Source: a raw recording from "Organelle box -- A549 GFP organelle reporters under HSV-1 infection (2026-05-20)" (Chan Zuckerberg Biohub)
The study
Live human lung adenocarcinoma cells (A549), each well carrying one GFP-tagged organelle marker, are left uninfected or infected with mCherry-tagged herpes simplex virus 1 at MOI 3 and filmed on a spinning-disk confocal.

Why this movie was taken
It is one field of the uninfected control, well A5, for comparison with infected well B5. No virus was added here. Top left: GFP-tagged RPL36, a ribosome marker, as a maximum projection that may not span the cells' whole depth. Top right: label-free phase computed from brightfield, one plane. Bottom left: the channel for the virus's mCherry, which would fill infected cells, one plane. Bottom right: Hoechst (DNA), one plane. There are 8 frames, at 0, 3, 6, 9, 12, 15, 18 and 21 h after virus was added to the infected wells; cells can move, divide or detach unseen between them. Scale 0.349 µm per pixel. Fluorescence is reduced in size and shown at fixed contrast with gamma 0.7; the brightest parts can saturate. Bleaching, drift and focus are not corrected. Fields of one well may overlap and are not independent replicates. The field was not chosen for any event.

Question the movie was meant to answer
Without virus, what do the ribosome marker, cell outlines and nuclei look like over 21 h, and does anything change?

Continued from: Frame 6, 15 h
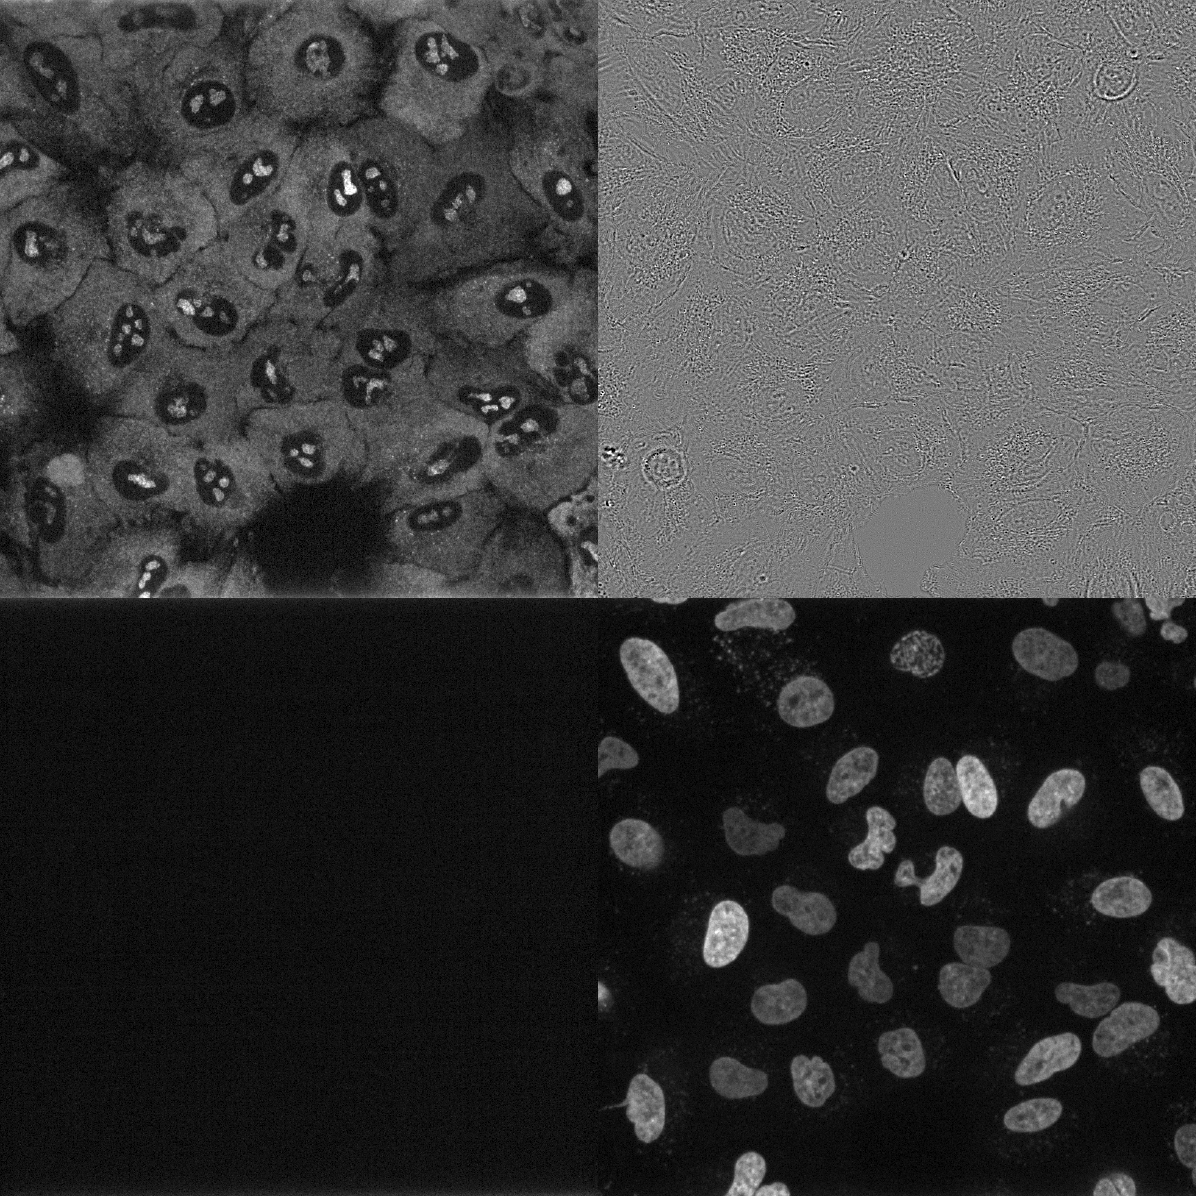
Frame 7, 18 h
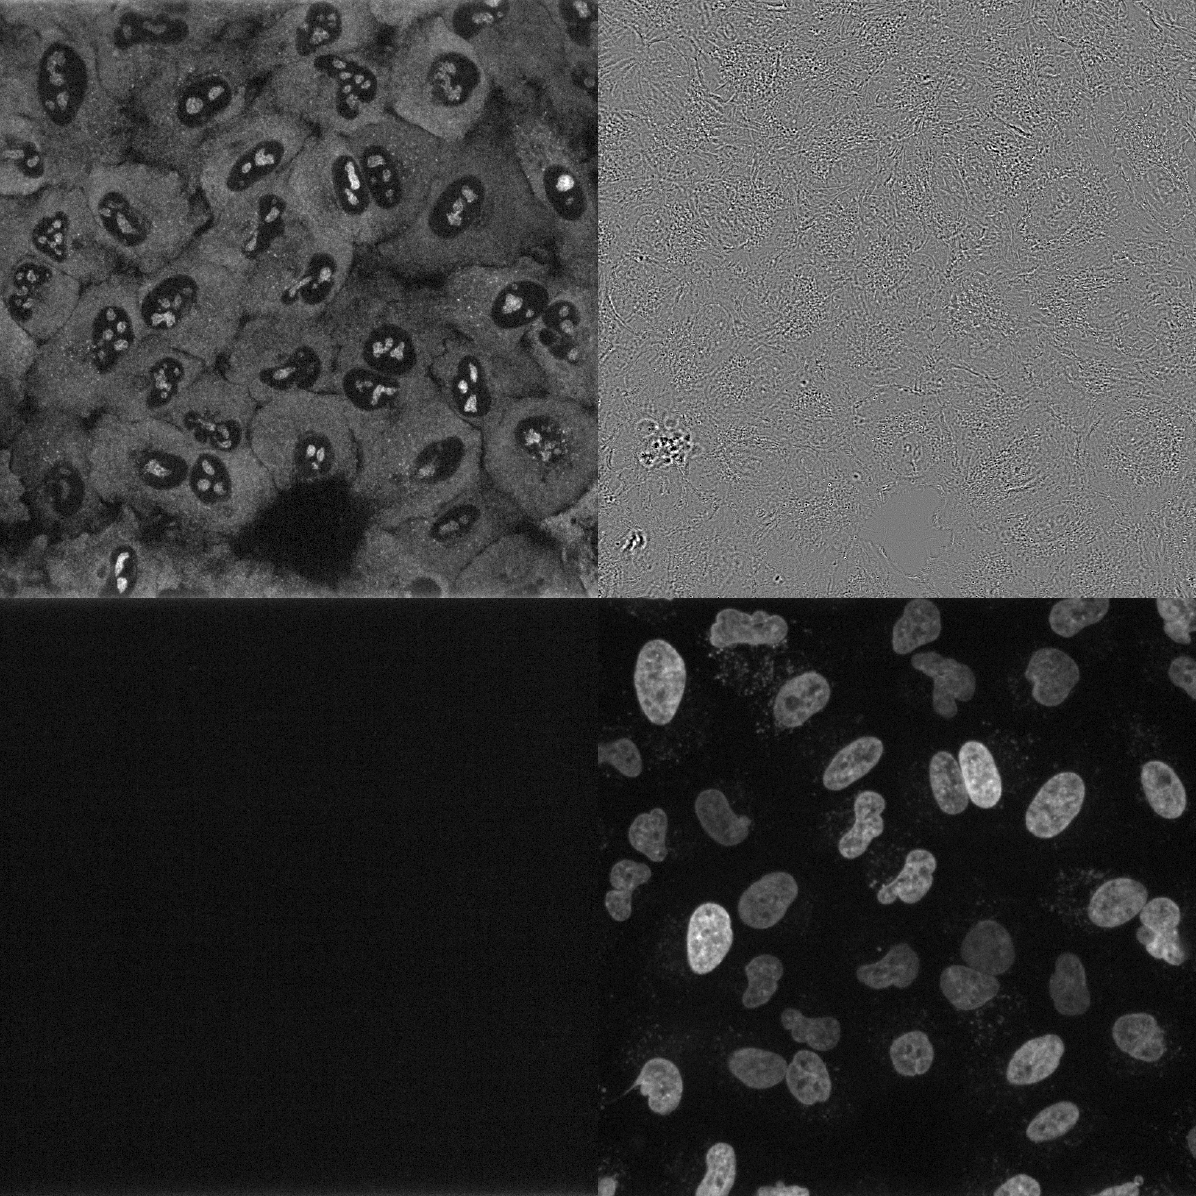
The sheet keeps proliferating: the prophase cell has divided, and two other cells appear to have divided unseen. In its place lie two smaller nuclei, one of them deeply lobed, each already holding several RPL36 nucleoli. Condensed chromatin thus became two ribosome-building nuclei within 3 h, supporting the prophase reading. At the left edge and in the lower left-centre, single nuclei have given way to pairs of small, lobed nuclei with fragmented nucleoli, most likely early G1 daughters. That is three divisions among about 40 nuclei, similar to the number inferred between 9 and 12 h.

Older nuclei are again regaining shape: a notched one in the right half and a two-lobed one in the left half are now smooth ovals, and the necked side lobe sits closer to its main body. The lower-left thread persists.

The island cell's corpse appears to have broken into a granular cluster and lost its RPL36 signal, fitting a disintegrating body that leaked or degraded its contents. The rounded upper-right cell is gone; it probably detached, though respreading is possible.

The gap has lost almost half its open ground, to about 600 µm². Its RPL36-dark area falls less, so thin, ribosome-poor lamellae are again leading the closure.

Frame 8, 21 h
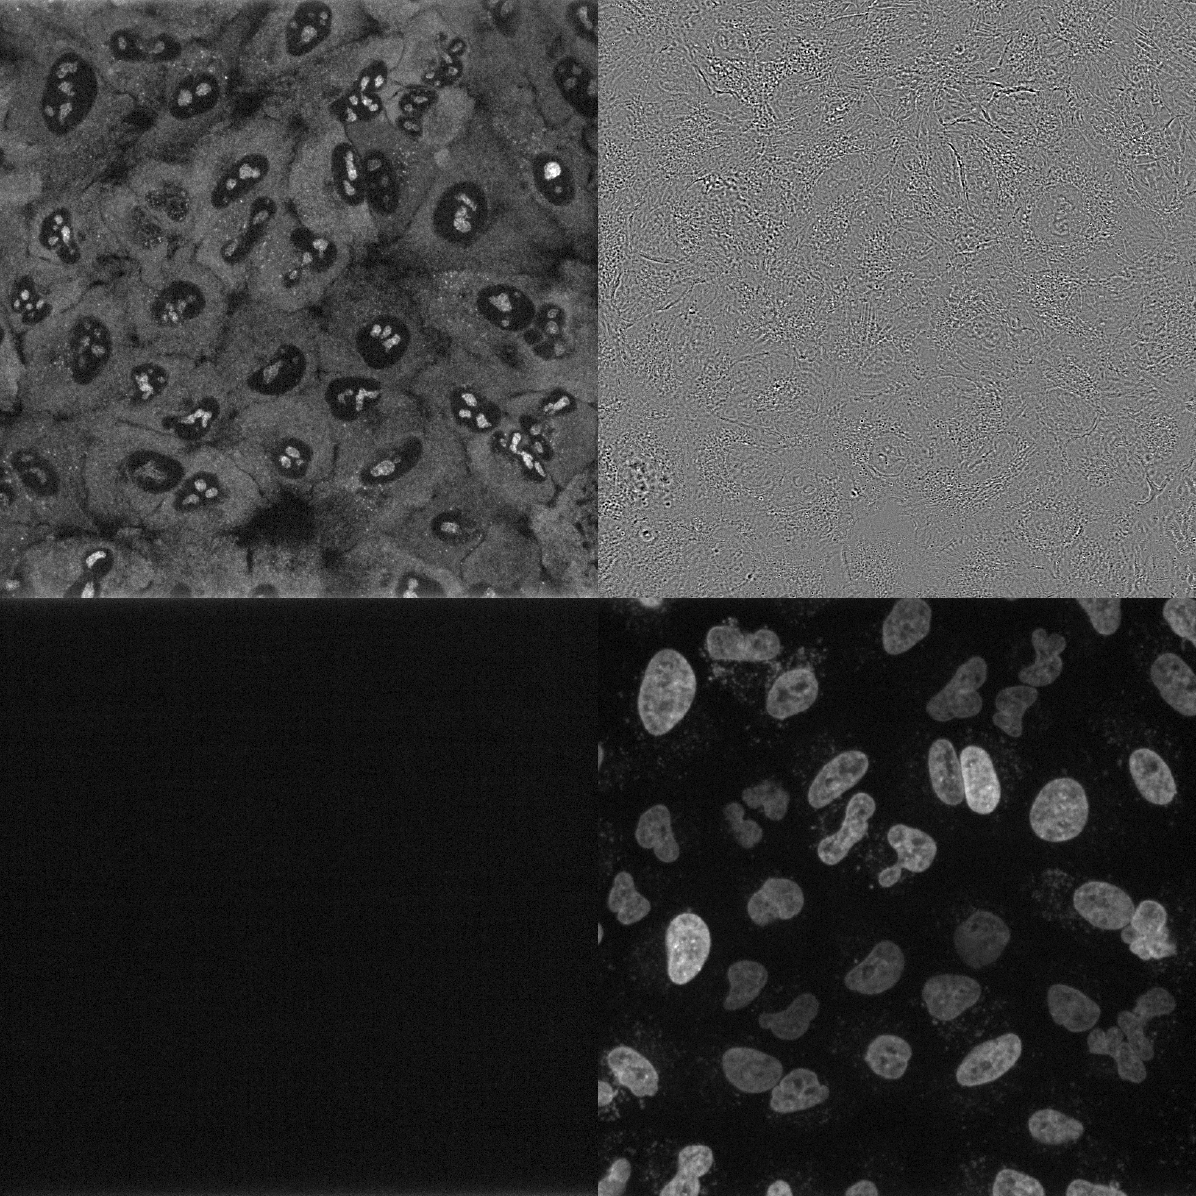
Division continues at about the same pace: three cells appear to have completed mitosis unseen since 18 h, in the upper right, the upper left-centre and near the right edge. Each single nucleus has given way to two small, lobed ones. The upper-right and right-edge pairs already hold several RPL36 nucleoli, but the left-centre pair has a greyish interior with only fine, dim RPL36 foci, as the daughters by the gap had at 9 h. This pair has probably just left mitosis, with nucleoli beginning to re-form and RPL36 not yet cleared from the nucleoplasm, though overlying cytoplasm could add signal.

Cells have nearly closed the gap, leaving only about 100 µm² of open ground. The step in bare ground resembles the previous one, but ribosome-rich cytoplasm has now followed the thin leading sheets in. The lower-left chromatin thread is no longer visible, perhaps broken or out of view.

Nuclear rounding is not one-way: a smooth left-half oval has creased, and the necked side lobe has pinched outward again.

With mCherry still empty, 21 h without virus brings gap closure, divisions, irregular nuclei, brief nucleolar loss and occasional death, all needed as baseline for the infected well.

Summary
These uninfected A549 cells made ribosomes, moved and divided for 21 h. RPL36-GFP follows large-subunit production: it stayed bright in most nucleoli, where subunits are assembled, and filled the cytoplasm, where ribosomes translate.

From 0 to 6 h the sheet covered open ground mainly by spreading and migration, with no mitosis visible in this field; bare ground fell from about 7,700 to 2,600 µm². Other fields of the well show mitoses at 0 and 6 h, so this was probably chance. At 9 h a mitotic cell had lost its nucleoli; by 12 h two daughters had rebuilt them. At 15 h a prophase-like nucleus kept one paler nucleolus; by 18 h two nuclei with several nucleoli lay in its place. More divisions were inferred at 9, 12, 18 and 21 h, with no clear late surge. New daughters typically had small, lobed nuclei with many nucleolar foci. Some later had fewer, larger nucleoli, consistent with fusion, and some rounded up, though not permanently.

One island cell collapsed from 0 to 6 h, probably by apoptosis; its corpse persisted to 15 h and appeared to break up by 18 h. A rounded cell in the upper right at 15 h may have been another death. By 21 h the last gap was almost closed and the sheet more crowded.

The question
Without virus, most cells kept distinct RPL36-positive nucleoli, a dark nucleoplasm and a spread outline throughout. What changed was the culture: the gap nearly closed (0 to 21 h), nuclei rose from about 30 to nearly 50 in the field, and individual cells rounded up, divided or died. Loss of bright nucleoli was confined to single cells in mitosis, just after it, or dying; in the filmed division it was reversed between 9 and 12 h. Lobed nuclei occurred from 0 h.

The movie answers clearly what these cells look like, but only partly what changes. Most divisions fell between frames. Perinuclear cytoplasmic RPL36 dims by about a fifth in the first 9 h, then stays level; bleaching, spreading or focus could explain that. One field cannot give rates or establish a viral effect; the infected well is needed.

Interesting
1. Lobed daughters and Hoechst threads (6 to 18 h at lower left; 9 to 12 h near the top, where one joins two nuclei) could mean faulty chromosome segregation or delayed envelope rounding. Light on dye-bound DNA is another candidate: a related Hoechst dye causes anaphase bridges that way (PMC10509460). The shapes are clear, the cause is not. Imaging every few minutes with H2B and lamin markers, BAF or RPA staining, and low-light or undyed controls would separate these.

2. The upper-right cell that rounded at 15 h seems to be one whose small nucleus already lacked bright nucleoli at 12 h, without condensed chromatin. Failing ribosome assembly might precede death, or cytoplasm over the nucleus might mask its nucleoli. The identity is probable, the meaning unknown. Frequent z-stacks with a caspase reporter and an rRNA-synthesis assay would tell.

3. Fine Hoechst specks outside nuclei, about 100 at 0 to 6 h, reach about 500 to 600 at 15 to 21 h, and another field of the well shows a smaller rise. They could be dye in lysosomes, mitochondrial DNA, engulfed debris or mycoplasma. Their increase is clear, their identity unknown. LysoTracker, anti-DNA staining, mycoplasma PCR and undyed controls would test this.

